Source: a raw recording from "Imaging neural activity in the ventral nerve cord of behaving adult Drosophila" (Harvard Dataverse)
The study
The authors open the dorsal thorax of adult flies so that two-photon microscopy can record nerve cord neurons while the legs remain free to move on a spherical treadmill.

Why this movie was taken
It is one whole trial of many, collected to assess the functional properties of DNa01 descending neurons, a pair whose axons run from brain to nerve cord. Split-GAL4 line SS00731 drives GCaMP6s (cyan, calcium) and tdTomato (red, activity-independent); white is both. Left: x-z cross-section of the neck connective, 0.104 µm/px across; vertical is depth, scale unknown, and optics elongate spots. Spots are not individually identified and may include other axons; the fly's left and right are unrecorded. Cyan rising relative to red reports calcium; shifts or changes shared by both suggest tissue motion, which is not corrected. Right: simultaneous infrared side view of the tethered female on the ball; yellow is a computed tint marking pixels that moved during that frame; black means no video (it covers 0.7-235.5 s). 325 frames, 0.727 s apart, each a smoothed mean of 2 scans, so steps and walking direction are not resolved. Behaviour is spontaneous apart from air puffs at 69.0, 151.6 and 184.3 s. No control group.

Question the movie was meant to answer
Does calcium in these axons change over the trial, and is any change related in time to the fly's movements or the puffs?

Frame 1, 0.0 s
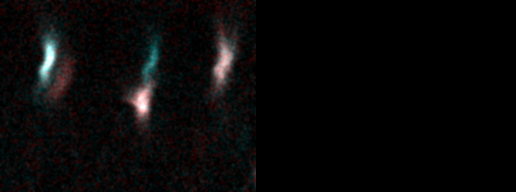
DNa01 neurons are a left-right pair of descending cells. Their dendrites gather signals in the brain, and their axons run through the neck connective to the nerve cord, where they can influence leg motor circuits; other work links them to walking and steering. When spikes travel down an axon, voltage-gated channels admit calcium, which GCaMP6s binds and reports over about a second or more, so brief bursts are blurred together. TdTomato, made in the same cells, does not sense calcium and provides the reference for tissue movement. The trial asks whether axonal calcium changes over time, and whether it does so with spontaneous movement or air puffs.

At the start, the connective contains several labelled axon profiles cut across. One lateral profile is strong in GCaMP relative to tdTomato, beside a dim, tdTomato-dominated neighbour. Near the middle, a thin GCaMP-dominated profile adjoins a bright one carrying both proteins, and the opposite lateral profile also carries both. These differences might reflect calcium, but unequal expression of the two proteins could equally explain them, so one frame cannot show which axons are active. Which profiles are DNa01 is also unknown. The fly is not yet on video, so its behaviour at this moment is unknown.

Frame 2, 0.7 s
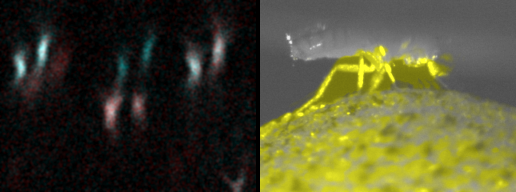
The fly is active as video begins: motion marks cover its legs and much of the ball's surface, so the legs are probably turning the ball, though steps and direction cannot be read. Its neck connective moves too. Nearly every labelled axon profile now appears twice, with the copies offset sideways by roughly 2.5 µm and, for most, in depth. No axon has branched or been added; the tissue probably jumped between the two scans averaged here, and a labelled structure enters at the lateral edge, as such a shift would produce. Neck or thoracic muscle contraction during leg movement could pull the connective this way.

Because GCaMP and tdTomato doubled together, the dimmer copies are not falling calcium. One copy of the lateral profile that carried both proteins looks richer in GCaMP than its twin, which could be a calcium rise between scans or a different slice through the axon. One frame cannot separate these.

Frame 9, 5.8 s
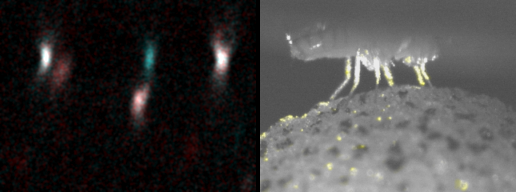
The fly moves vigorously through most of this interval, then nearly stops: by 5.8 s it is standing on a ball with only scattered motion marks. The connective settles too. The doubled profiles have merged into single ones, supporting tissue motion as the cause of the doubling. The lower middle profile dims and recovers in both proteins, as it would when shifting through the imaging plane.

The two lateral profiles also change in GCaMP relative to tdTomato, and not in step. Around 2-3 s one is GCaMP-rich while its opposite is tdTomato-rich; the opposite then gains GCaMP at 4.4-5.1 s, and both lose relative GCaMP as the fly stops. The middle profiles keep roughly their own ratios, so fixed expression differences alone do not explain this. Probably calcium rose and fell separately on each side. If these axons are the DNa01 pair, their imbalance could carry a steering command, but direction is unresolved. Sampling different axonal depths, or saturated brightness, remains possible, and one bout cannot establish a link to movement.

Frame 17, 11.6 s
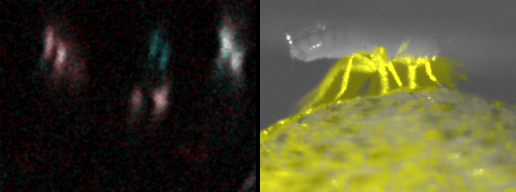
While the fly stands still, calcium probably falls in both lateral axons. From 5.8 to 8.7 s each loses GCaMP relative to tdTomato step by step, and neither moves. The middle profiles keep roughly their own ratios. A steady decline over about 3 s fits calcium clearance plus slow GCaMP6s unbinding after descending spikes stop or slow, and the still tissue weakens the depth-sampling explanation I raised earlier.

By 9.4 s the legs and ball move vigorously, with no puff delivered, and the connective stretches, then doubles again. Both lateral axons are still tdTomato-dominated then. By 10.9 s the one without the dim neighbour has become GCaMP-rich, and it stays so at 11.6 s in both copies; its opposite stays tdTomato-dominated, regaining only a little GCaMP. Spiking has probably resumed mainly on one side, perhaps as a steering bias, though direction is unresolved. Because the sensor lags, the calcium rise trailing movement does not show which came first.

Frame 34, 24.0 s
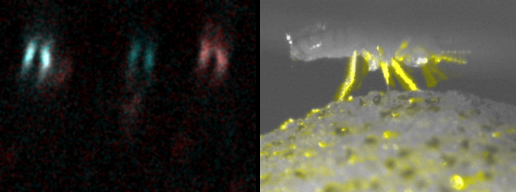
Both lateral axons probably carry raised calcium during this long walking-like bout, and then their balance reverses. The axon beside the dim neighbour, tdTomato-dominated at 11.6 s, gains GCaMP by 13.8 s, and both are GCaMP-rich at 17.4-19.6 s while legs and ball move vigorously. The opposite axon then loses relative GCaMP from about 21 s and is tdTomato-dominated at 24.0 s; its partner stays GCaMP-rich. Both doubled copies on each side agree, and the upper middle profile stays GCaMP-dominated, so tissue shift alone fits poorly. The lower middle profile dims in both proteins, which does look like movement out of plane.

Most of that one-sided fall happens while the ball is still being driven hard; only at 24.0 s is the ball slowing and are the front legs held off it. One axon can therefore lose calcium in mid-bout, so these signals do not simply follow overall movement. A side-specific command, possibly steering, could explain this, but turning is unresolved.

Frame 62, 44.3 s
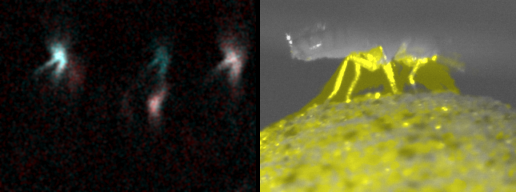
Calcium probably falls in both lateral axons when the fly stops driving the ball, then returns on one side per bout as walking-like movement resumes, with no puff. By 27.6 s the ball is still and both axons are tdTomato-dominated, although the front legs move off the ball, perhaps grooming. Both stay low at 30.5 s, when the fly stands with all motion ceased. The signal therefore does not follow leg movement in general, but fits better with moving the ball.

In the next bout (31-36 s) only the axon without the dim neighbour regains GCaMP, reaching about even by 35.6 s, while its partner stays low. The fly then stops for a little over a second, and the raised axon starts to fall. When driving resumes at 38 s the partner rises quickly, and from about 41 s it is the richer, still so at 44.3 s. The favoured side therefore changes across a brief stop. The upper middle profile keeps its GCaMP excess through the same tissue distortions, favouring calcium over motion. This alternation could reflect steering, but turning remains unmeasured.

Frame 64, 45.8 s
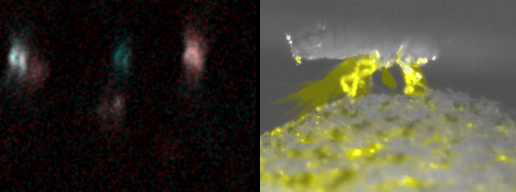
Calcium is probably starting to fall in both lateral axons as the fly drives the ball less, without a puff. Through 45.1 s the legs still reach the ball and much of its surface moves, and the axon beside the dim neighbour stays GCaMP-rich in both copies. By 45.8 s the visible legs are folded close under the body and ball motion is patchier. That axon has become more evenly mixed, while its opposite leans further toward tdTomato. The upper middle profile dims but stays GCaMP-dominated, so the lateral change is not simply shared GCaMP loss. It is small and rests on one motion-blurred frame, so depth sampling remains possible. The side-to-side imbalance persists.

The whole connective also shifts about 4 µm sideways, with the profiles keeping their spacing, and the lower middle one dims in both proteins. The jump is already under way at 45.1 s, when every profile is doubled, just before the legs are seen folded. Muscle contraction around this posture change probably pulled the neck tissue; no axon moved independently.

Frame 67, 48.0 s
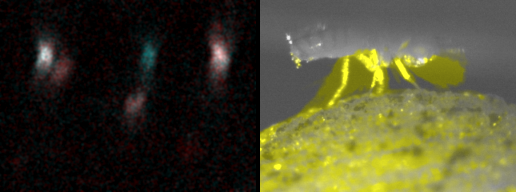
Calcium probably keeps falling in both lateral axons during the lull, then begins to rise in one as the fly drives the ball harder again, with no puff. At 46.5 s the axon beside the dim neighbour has lost its GCaMP excess and its opposite is more strongly tdTomato-dominated, which supports the decline I tentatively read at 45.8 s. By 47.2 s the legs extend to the ball and ball motion spreads, yet the opposite axon still looks low. It gains GCaMP only at 48.0 s, when most of the ball surface moves, while its partner stays roughly even, so the imbalance shrinks. This lag could reflect slow sensor reporting or a later descending command, perhaps steering; one frame cannot settle it.

The connective slides back about 2.5 µm with the profiles' spacing largely kept, probably as leg posture changes. The upper middle profile stays GCaMP-dominated throughout, so shared tissue motion explains the lateral change poorly, though depth sampling remains possible.

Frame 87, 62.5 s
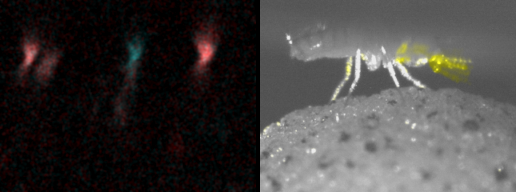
Calcium probably rises and falls twice in both lateral axons, this time nearly together, as the fly drives the ball, stops, restarts and stops again without a puff. Both are high at 50.2 s as ball motion wanes, and both are tdTomato-dominated by 53.1 s, when the fly stands still. Walking-like movement is back at 55.2 s while they remain mostly low; both are high again from 57.4 s. They stay high at 60.3 s with the ball nearly stopped, then are low by 62.5 s, a fall with a time constant near 3 s on both sides that fits slow calcium clearance and sensor unbinding.

At 61-62.5 s the front legs keep moving off the still ball, probably grooming, and the signal falls regardless, which again ties it to driving the ball rather than leg movement in general. The shared timing suggests a bilateral walking-related drive, so steering alone does not explain these axons.

The lower middle profile smears and dims as the tissue deforms, yet lateral ratios are high or low at differing tissue positions while the upper middle one stays GCaMP-dominated, favouring calcium.

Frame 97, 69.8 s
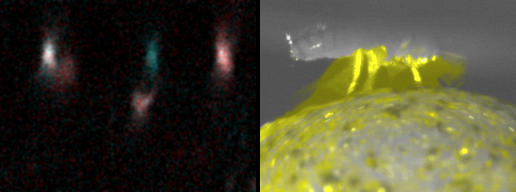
Calcium probably rises again in both lateral axons as the fly resumes driving the ball, first spontaneously and then after the first air puff. At 64.0 s, with legs on a still ball, both are strongly tdTomato-dominated, and they remain so as movement restarts at 64.7 s. The axon beside the dim neighbour gains some GCaMP by 66.1 s; its opposite follows by 67.6 s, more weakly. This again fits a shared walking-related drive with a side bias, though sensor lag hides whether spiking preceded movement.

The ball slows at 68.3 s with the front legs tucked in, and neither axon rises further; the opposite slips back a little. The puff comes at 69.0 s, and by 69.1 s legs and ball move vigorously. At 69.8 s the first axon has climbed to about even and its opposite has begun to gain. The puff may therefore have restarted movement, with descending drive following. Calcium was already partly raised, and one puff cannot separate a sensory response from renewed walking. The upper middle profile stays GCaMP-dominated, so shared motion explains the lateral change poorly.

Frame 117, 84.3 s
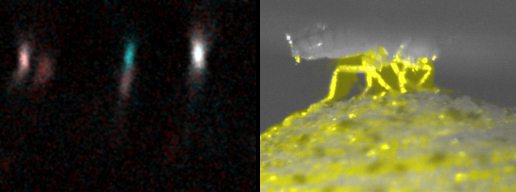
Calcium probably rises in both lateral axons within about 1.5 s of the puff as the fly drives the ball, then the two part company. At 70.5 s the axon beside the dim neighbour is GCaMP-rich and its opposite is up as well. The first then stays mostly high through 82.1 s, while its opposite falls back to tdTomato-dominated by 73.4 s, although the ball is moving, and recovers to nearly even from 75.6 s onward. A brief shared rise followed by separate courses fits a walking-related drive with a changing side bias better than a fixed puff response, but the puff may have restarted walking and so raised calcium indirectly.

The ball slows sharply at 82.1 s while the front legs move, and it is turning again by 82.9 s. The first axon then falls to tdTomato-dominated by 84.3 s while its opposite stays near even, so the balance reverses. A pause shorter than a second need not silence both sides, and the partner's persistence points to separate drive, possibly steering.

The connective shifts and doubles, yet the upper middle profile stays GCaMP-dominated, favouring calcium over tissue motion.

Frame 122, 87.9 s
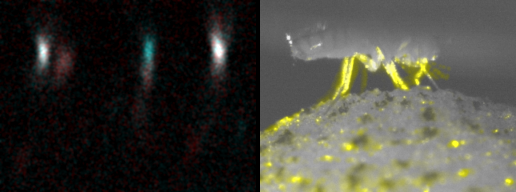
Calcium probably rises again in the axon beside the dim neighbour as the fly drives the ball, with no puff. This axon is still tdTomato-dominated in both copies at 85.0 s and leans that way at 85.8 s, although legs and ball move vigorously. It becomes GCaMP-rich within one frame, by 86.5 s, and stays so in both copies at 87.2 s, about 4 s after the ball restarted. Slow sensor reporting alone would hardly take so long, so its descending drive probably returned later than the movement.

Its opposite stays nearly even throughout, so the side imbalance closes because one axon recovers rather than because both change.

By 87.9 s the ball is slowing, legs still move, probably the front pair grooming, and both lateral axons lose a little GCaMP, perhaps starting to decay. The connective shifts and doubles, but the upper middle profile stays GCaMP-dominated, favouring calcium.

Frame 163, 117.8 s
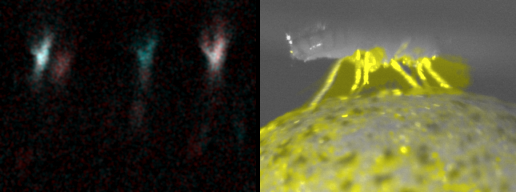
Calcium probably falls in both lateral axons at each stop and returns unequally, ending lopsided in a long walking-like bout with no puff. Both dip when the fly halts near 88.7 s and are nearly even again by 92.3 s after it restarts. When it stands still from 93.8 to 96.0 s they fall together, with a time constant near 3 s, to strongly tdTomato-dominated. A short bout at 97-98 s then raises only the axon beside the dim neighbour; its opposite keeps falling, through a second stop in which the front legs move off the ball, to one of its lowest levels at 101.8 s.

The long bout begins at about 101 s. The first axon is GCaMP-rich from 102.5 to 117.8 s, with only brief returns to even; its opposite recovers steeply by 103-104 s but then fluctuates between near even and tdTomato-leaning, below its partner throughout. Vigorous movement therefore does not require equal calcium on both sides. A shared walking drive plus a sustained side bias, possibly steering, could explain this, though turning is unmeasured.

The connective doubles and deforms, yet the upper middle profile stays GCaMP-dominated, favouring calcium over tissue motion.

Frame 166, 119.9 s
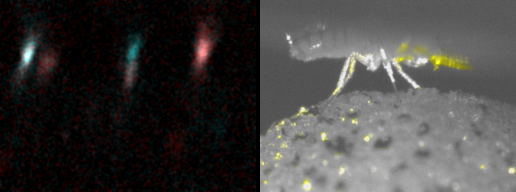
Calcium probably falls in the lateral axon opposite the dim neighbour as the fly stops driving the ball, while its partner stays high. Legs and ball still move strongly at 118.5 s, when this axon is bright in both proteins, so near-saturation may hide its ratio. By 119.2 s the ball has almost stopped and the axon leans toward tdTomato; by 119.9 s it is clearly tdTomato-dominated. Its tdTomato remains bright, so the axon has not simply left the imaging plane. A fall over about 1.4 s fits reduced spiking followed by calcium clearance and sensor unbinding.

The partner remains GCaMP-rich, only slightly more even at 119.9 s. It may be decaying from a higher level or still receiving side-specific drive. The front legs, probably, move off the still ball, so leg movement alone does not sustain calcium on both sides.

The connective settles and shifts as a whole, and its doubled profiles merge, while the upper middle profile stays GCaMP-dominated; tissue motion explains the one-sided fall poorly. No puff occurred.

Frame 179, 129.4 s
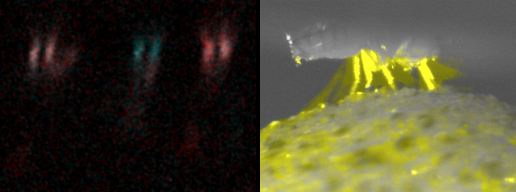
Calcium probably finishes falling in both lateral axons while the ball stays still, then returns as the fly drives it again, with no puff. The axon beside the dim neighbour loses its GCaMP excess by 121.4 s and is strongly tdTomato-dominated by 125.0 s. Its decline supports decay from a higher level over sustained one-sided drive, which I left open at 119.9 s, although its spiking may have stopped later than its opposite's. The front legs keep moving off the ball through 122.8 s, so probable grooming again fails to maintain this calcium.

At 126.5 s legs and ball are moving again, yet both axons remain low. The opposite starts to regain GCaMP at 127.2 s and the first at 128.0 s; by 129.4 s both have roughly doubled their GCaMP relative to tdTomato, the first slightly more, but neither is near its earlier level. This delay of one to two seconds could reflect slow sensor reporting or weak descending drive early in the bout.

The connective doubles and the lower middle profile changes depth, but the upper middle one stays GCaMP-dominated, favouring calcium.

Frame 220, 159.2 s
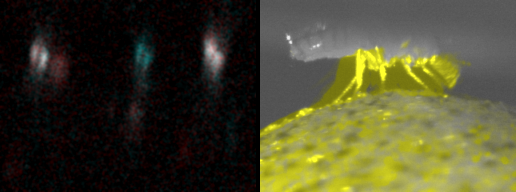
Calcium probably follows a series of stops and starts around the second puff. Both lateral axons reach a moderate level by 131.6 s as a bout ends, then fall; by 134.5 s both are tdTomato-dominated, and at 139.6 s they are near their lowest although the front legs have been moving off the still ball, probably grooming. A short bout at 140-143 s raises the axon beside the dim neighbour to about even within 2-3 s, while its opposite stays low. The fly is standing at 143.9 s with that one-sided signal already decaying. In the next bout both rise, the opposite included, by 147.6 s.

The fly then stops, and both axons are falling as it stands at 149.8-150.5 s, before the 151.6 s puff. Ball and legs move vigorously by 151.9 s, and both axons climb, the first to GCaMP-rich and the opposite to nearly even by 154.1 s. After another stop at 156-158 s both fall, and by 159.2 s they are recovering in a bout that no puff started. The puff therefore probably raised calcium by restarting movement; a separate sensory response is not shown. The upper middle profile remains GCaMP-dominated, favouring calcium.

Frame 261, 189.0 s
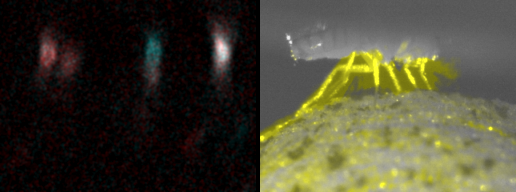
Calcium probably falls in both lateral axons at a stop and returns one side first, drains at a longer rest, then returns on the other side first after the third puff. Near 163-164 s both axons are high, the one opposite the dim neighbour slightly more so. The fly stops at 165.0-166.5 s and both become tdTomato-dominated. When it drives the ball again the axon beside the dim neighbour is GCaMP-rich by 168.7 s, while its opposite stays tdTomato-leaning until about 170.8 s. From 173.8 s the ball is still and both drain over about 6 s, although the front legs move off it, probably grooming.

The fly stands at 181-183 s with both axons near their lowest, the cleanest pre-puff baseline so far. The puff comes at 184.3 s; the ball is moving by 184.7 s, and the opposite axon is already rising. Its partner starts more slowly and is still tdTomato-dominated at 189.0 s, when the opposite is nearly even. The first puff was followed by the reverse bias, so these axons probably report puff-evoked walking or steering rather than a fixed puff response. Movement and calcium appear in the same frame, so their order is hidden. The upper middle profile stays GCaMP-dominated, favouring calcium.

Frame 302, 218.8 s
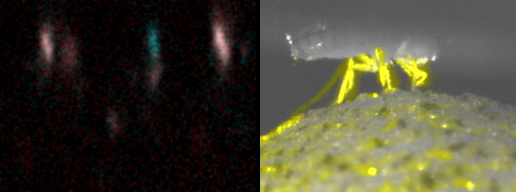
Calcium probably rises in both lateral axons after the third puff, drains partly at rest, returns unequally, and then swaps sides during renewed driving of the ball. The axon beside the dim neighbour has become GCaMP-rich by 190.5 s and remains so at 194.1 s, while its opposite stays high, so the one-sided response at 189.0 s was transient. When all motion stops at 197.7-199.9 s both fall, the opposite further.

When the ball moves again the first axon is GCaMP-rich within about 1.5 s, but its opposite keeps falling until 202 s and recovers to near even only by 203.6 s. The first stays clearly the richer until 213 s. At 213.7 s the ball slows with the legs gathered under the body; the first axon then falls, tdTomato-leaning by 215.2 s, while its opposite rises to GCaMP-rich and stays high to 216.6 s, with the ball driven again. This reversal points to separate drive to the two sides, possibly steering. The fly halts at 217.4 s, and at 218.8 s, with legs close under the body and patchier ball motion, both lean toward tdTomato.

A deeper profile becomes clearer, probably through tissue displacement, while the upper middle profile stays GCaMP-dominated, favouring calcium for the lateral changes.

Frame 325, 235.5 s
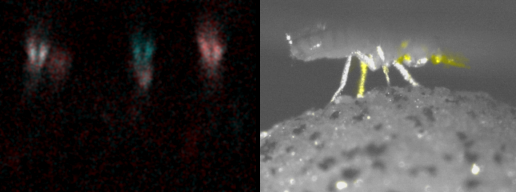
Both lateral axons probably complete one more calcium cycle as the fly drives the ball, stops, restarts and stops again, without a puff. At 221.7 s only the axon opposite the dim neighbour regains GCaMP, to nearly even. Both are tdTomato-dominated by 224.6 s, when the fly stands still, and remain so as movement restarts at 226.8 s. By 229.7 s vigorous ball motion accompanies a strong GCaMP gain in the axon beside the dim neighbour and a smaller one in its opposite. By 235.5 s the ball is still, and they have fallen to nearly even and tdTomato-leaning, consistent with slow clearance from unequal levels. A probable front leg moves off the ball, again without sustaining the signal.

The upper middle profile stays GCaMP-dominated through shifts and doubling, favouring calcium. Across the trial, lateral calcium mostly follows driving of the ball, with a variable side bias, perhaps steering; three puffs cannot establish a separate puff response. Sensor lag leaves cause and order open.

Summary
DNa01 axons run from brain to nerve cord, where they can influence leg circuits. Spikes admit calcium, which GCaMP6s reports slowly; tdTomato controls for tissue movement. Two lateral axons, possibly the DNa01 pair, gained and lost GCaMP relative to tdTomato repeatedly, probably as calcium rose and fell. Both were usually higher while the fly drove the ball, and both drained with a time constant of roughly 3-4 s at most stops (5.8-8.7, 50.9-53.8, 59.6-64.0, 93.8-96.0, 223.2-226.1 s). The side with more GCaMP varied: it switched between 34.2 and 44.3 s, at 82-85 s and at 213-216 s, whereas the axon beside the dim neighbour dominated from 103 to 118 s. Probable front-leg grooming off a still ball did not sustain the signal. After each of the three puffs the ball moved within a frame and lateral calcium rose, unequally. Connective movement often doubled or displaced the profiles by 2-4 µm, but the upper middle profile stayed GCaMP-dominated throughout.

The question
Partly. Calcium very probably changes in both lateral axons, because their GCaMP rises and falls several-fold while tdTomato changes little, and doubled copies mostly agree. The changes follow driving of the ball (correlation about 0.7 on each side, best when calcium lags by about 1.5 s); sensor delay and averaging hide which came first. Movement can coincide with low signal on one side (101.8 s) or early in a bout (129.4 s). The puffs do not show a separate response. Before the first, calcium was partly raised; before the second it was falling as the fly stood (149.8-151.2 s); before the third it was low (183.9 s). Each time it rose once the ball moved, but unprompted starts from similarly low levels (9.5, 54.5, 227.6 s) gave comparable rises. Axon identity, turning and uncorrected tissue motion remain limits, as does the lack of a control group.

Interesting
1. The two lateral axons often differ, and the favoured side switches, often around a brief stop or slowing of the ball (36-37, 82, 165-166, 213.7 s). This could be a steering command on top of shared walking drive: in paired recordings, turning speed follows the right-left difference in DNa01 firing [PMC12279373]. I am fairly sure of the imbalance, unsure of its meaning here. Measuring ball rotation with faster, ratiometric imaging, then activating one axon at a time, would test it.

2. Calcium drains about as fast while the front legs move off a still ball (121-123, 136-140, 174-180 s) as while the fly stands motionless, so these axons may serve walking rather than leg movement in general. I am fairly sure of the decay; grooming is inferred. Scoring behaviour from several cameras and comparing matched leg-movement bouts would test this.

3. The upper middle profile stays GCaMP-dominated through walking, rest and puffs. Two other flies of this dataset show a similar GCaMP-dominated profile between two lateral ones, steady while the lateral ones rise with driving, so it is probably a regular member of this line's pattern. It could be another cell type, a steadily active axon, or one with little tdTomato, in which case it is a weak control for ratio changes. I am sure of the persistence only. Tracing single labelled cells and imaging a calcium-insensitive GFP beside tdTomato would help.

